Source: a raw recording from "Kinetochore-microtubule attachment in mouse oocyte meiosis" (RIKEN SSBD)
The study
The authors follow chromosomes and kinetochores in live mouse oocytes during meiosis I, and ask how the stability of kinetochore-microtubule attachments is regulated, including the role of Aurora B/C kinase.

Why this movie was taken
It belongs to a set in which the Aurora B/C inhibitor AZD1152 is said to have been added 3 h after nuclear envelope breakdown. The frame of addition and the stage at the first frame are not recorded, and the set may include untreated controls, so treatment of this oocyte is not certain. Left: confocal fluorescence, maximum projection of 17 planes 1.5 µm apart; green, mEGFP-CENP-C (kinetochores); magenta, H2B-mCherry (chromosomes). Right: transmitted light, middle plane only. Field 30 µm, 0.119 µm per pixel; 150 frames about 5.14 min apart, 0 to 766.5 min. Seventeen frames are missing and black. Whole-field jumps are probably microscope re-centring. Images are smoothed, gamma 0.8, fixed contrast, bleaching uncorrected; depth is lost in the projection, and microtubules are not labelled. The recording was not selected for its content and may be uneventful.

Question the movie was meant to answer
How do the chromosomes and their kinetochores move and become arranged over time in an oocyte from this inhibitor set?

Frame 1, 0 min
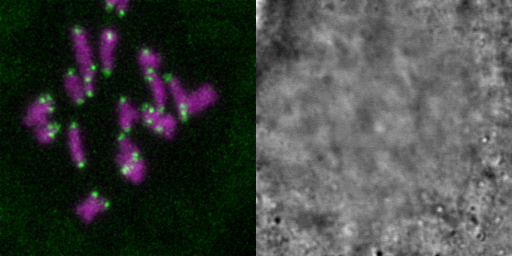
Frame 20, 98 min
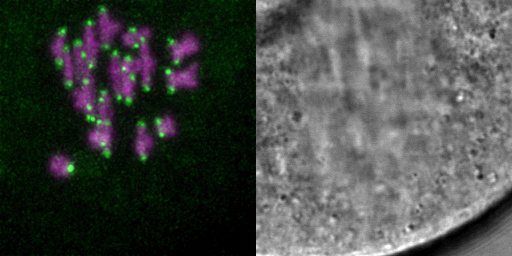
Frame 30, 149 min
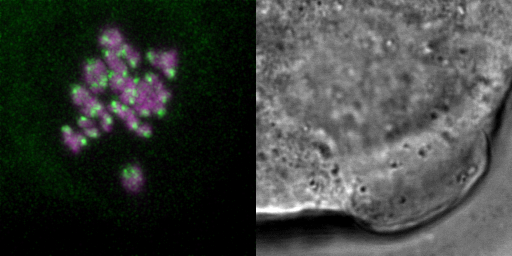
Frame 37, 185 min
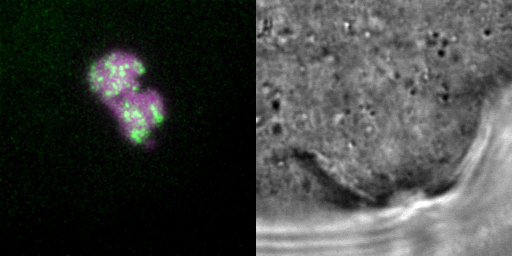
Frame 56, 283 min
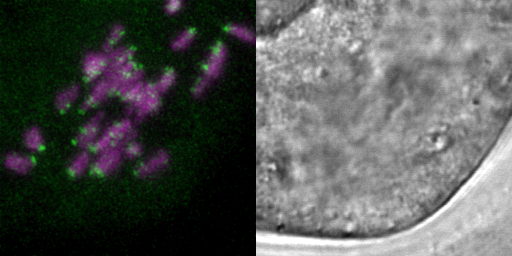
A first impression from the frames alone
The early cortical bulge lies over the single misaligned bivalent, before any visible homolog separation. Seen: at 149 min the cortex bulges over a granule-poor layer while the main group still lacks two separating sets. Comparing the two panels by eye, the outlying bivalent falls inside or at the border of that granule-poor layer, several µm nearer the cortex than the other chromosomes. Known: chromatin near the mouse oocyte cortex can signal through Ran-GTP to change cortical actin and myosin. Inference: one stray bivalent may have set the place, and perhaps the early timing, of the protrusion. The notes treat the outlier and the bulge separately. Caveats: the transmitted-light image is one plane and the fluorescence is a projection, so the bivalent may lie above or below the bulge. The spindle pole may also lie there, and this is one event.

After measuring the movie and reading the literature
Early egg bulge beside a stray chromosome pair
In one mouse egg cell the surface bulged about 10 minutes before the chromosome pairs visibly separated, with one stray pair at the edge of the bulge; whether that pair helped place the bulge cannot be told, and ordinary bulging over the end of the spindle is the likelier cause.

When a mouse oocyte divides, the cortex over one spindle pole pushes out to form the first polar body. The first reader saw the cortex bulging at 149 min beside one stray bivalent, before the homologs had parted, and suggested that the stray chose the place and perhaps the time.

What cannot be tested comes first. Depth, actin and microtubules are not available, so the cause remains open, and the overlap itself could come from a projection laid beside one transmitted plane.

What is seen, in one oocyte: the bulge is real (18.5 by 6.2 µm), and begins between frames 28 and 30. The stray lies in the granule-poor layer, but at the base of the bulge, 18.5 degrees (11-26) from its centre. The bulge centre is 8-11 degrees from the chromosome axis then, and 4-8 degrees at frames 34-35. Kinetochore spread does not rise until frames 32-33, so the bulge leads visible separation by about 10 min, within the limits of 5-min sampling and a missing frame.

The other movies are mixed. Two of two oocytes without a single stray bivalent still bulge (L12, L15), so a stray is not needed. In L18 a stray sat 2.5-5.2 µm from the imaged cortex for about 30 min with a smooth edge, and deformation appeared as stretching began; nearness alone was not enough there. Against my reading, the stray was on the bulge side in two of two oocytes, and in L18 the visible deformation at frames 32 and 34 was nearer the stray's direction than the axis. That bulge is cut off by the field, so it is weak evidence, but it prevents a general claim that the bulge follows the spindle and not the stray.

The closest paper opened, PMC6168559, found that protrusion in meiosis I is confined to the leading pole, needs a spindle and Cdk1 inactivation, and that cortical chromosomes alone give no sustained protrusion. It makes pole-driven protrusion the likeliest account, about 75%. It also found no protrusion before anaphase in 20 of 20 oocytes, so the short lead here is not explained by it alone. The same paper saw protrusion without segregation under Cdk1 inhibition; a similar uncoupling by Aurora inhibition is untested, because treatment is unrecorded and there is no control. Chromatin signals to the cortex are established, so a bias by the stray remains possible.

The source record and abstract do not mention this; the paper itself was not found. What remains is one early bulge with a stray bivalent at its edge, most likely ordinary polar body protrusion.

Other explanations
1. The stray set or biased the place of the bulge (reader's reading), about 10%. For: co-location 2 of 2; L18 directions at frames 32 and 34; chromatin Ran-GTP acts on the cortex at a distance (PMC8448345, PMC3690527). Against: 18.5 degrees off centre and at the base in the main movie; 2 of 2 oocytes without a stray bulge.
2. The stray set the early timing, about 4%. Against: about 30 min near the cortex in L18 without a visible bulge; an early ring in L15 with no single stray. For: the main-movie lead itself.
3. Coincidence in projection, with outlier and bulge at different depths, about 10%; not testable here.
For the timing only: 4. Sampling and plane effects make the lead apparent, about 45%. For: 5-min steps, black frame 29, shifting plane. Against: frames 30 and 31 both show unchanged axial spread.
5. Aurora B/C inhibition delays homolog separation relative to Cdk1 fall, about 35%. For: L15 ring at frames 30-31 before chromatin elongation at 32; protrusion without segregation under Cdk1 inhibitor (PMC6168559). Against: treatment of this oocyte is unrecorded and no untreated control was available.

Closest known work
Nearest: PMC6168559 (Wei 2018; opened). Same: mouse meiosis I protrusion over the leading spindle pole; cortical chromosomes without a spindle never gave a sustained protrusion in 16 oocytes, with small transient ones in 3. Differs: protrusion never preceded anaphase (20 of 20), whereas here it led visible separation by about 10 min in 1 oocyte; the passages read do not discuss one stray bivalent. What is left as new: that single timing difference, under presumed Aurora inhibition.
PMC3690527 (opened): Ran-GTP-dependent Cdc42 activity and F-actin over chromosomes; dispensable for the first polar body. Whole chromosome sets, not one stray.
PMC8448345 (opened): distance-dependent Ran-GTP cortical polarity, protrusions over each chromatid cluster; meiosis II.
PMC3179692 (opened): DNA beads induce an actin cap; chromosome-induced cap protrudes; meiosis II.
PMC3220673 (abstract only): one bivalent can block polar body extrusion through the checkpoint; a different role.

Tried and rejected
1. My first version said the bulge 'follows the spindle, not the stray'. Withdrawn as a general claim: it holds in 1 oocyte, and L18 leans the other way.
2. Automatic chromatin-to-cortex distance in frames 50 onward, meant to show that chromatin near the cortex does not raise a bulge: rejected, since the band mask also kept vacuole edges. The mask gave false short distances for the main group in early frames too; only outlier values next to a visible cortex are used.
3. PCA length as a separation clock: rejected, it first measures plate width. Axial kinetochore spread does detect the visible separation at frames 32-34.
4. L15 for position: oblique view. L18 apex and chord angles: bulge cut by the field, only the centroid is quoted.

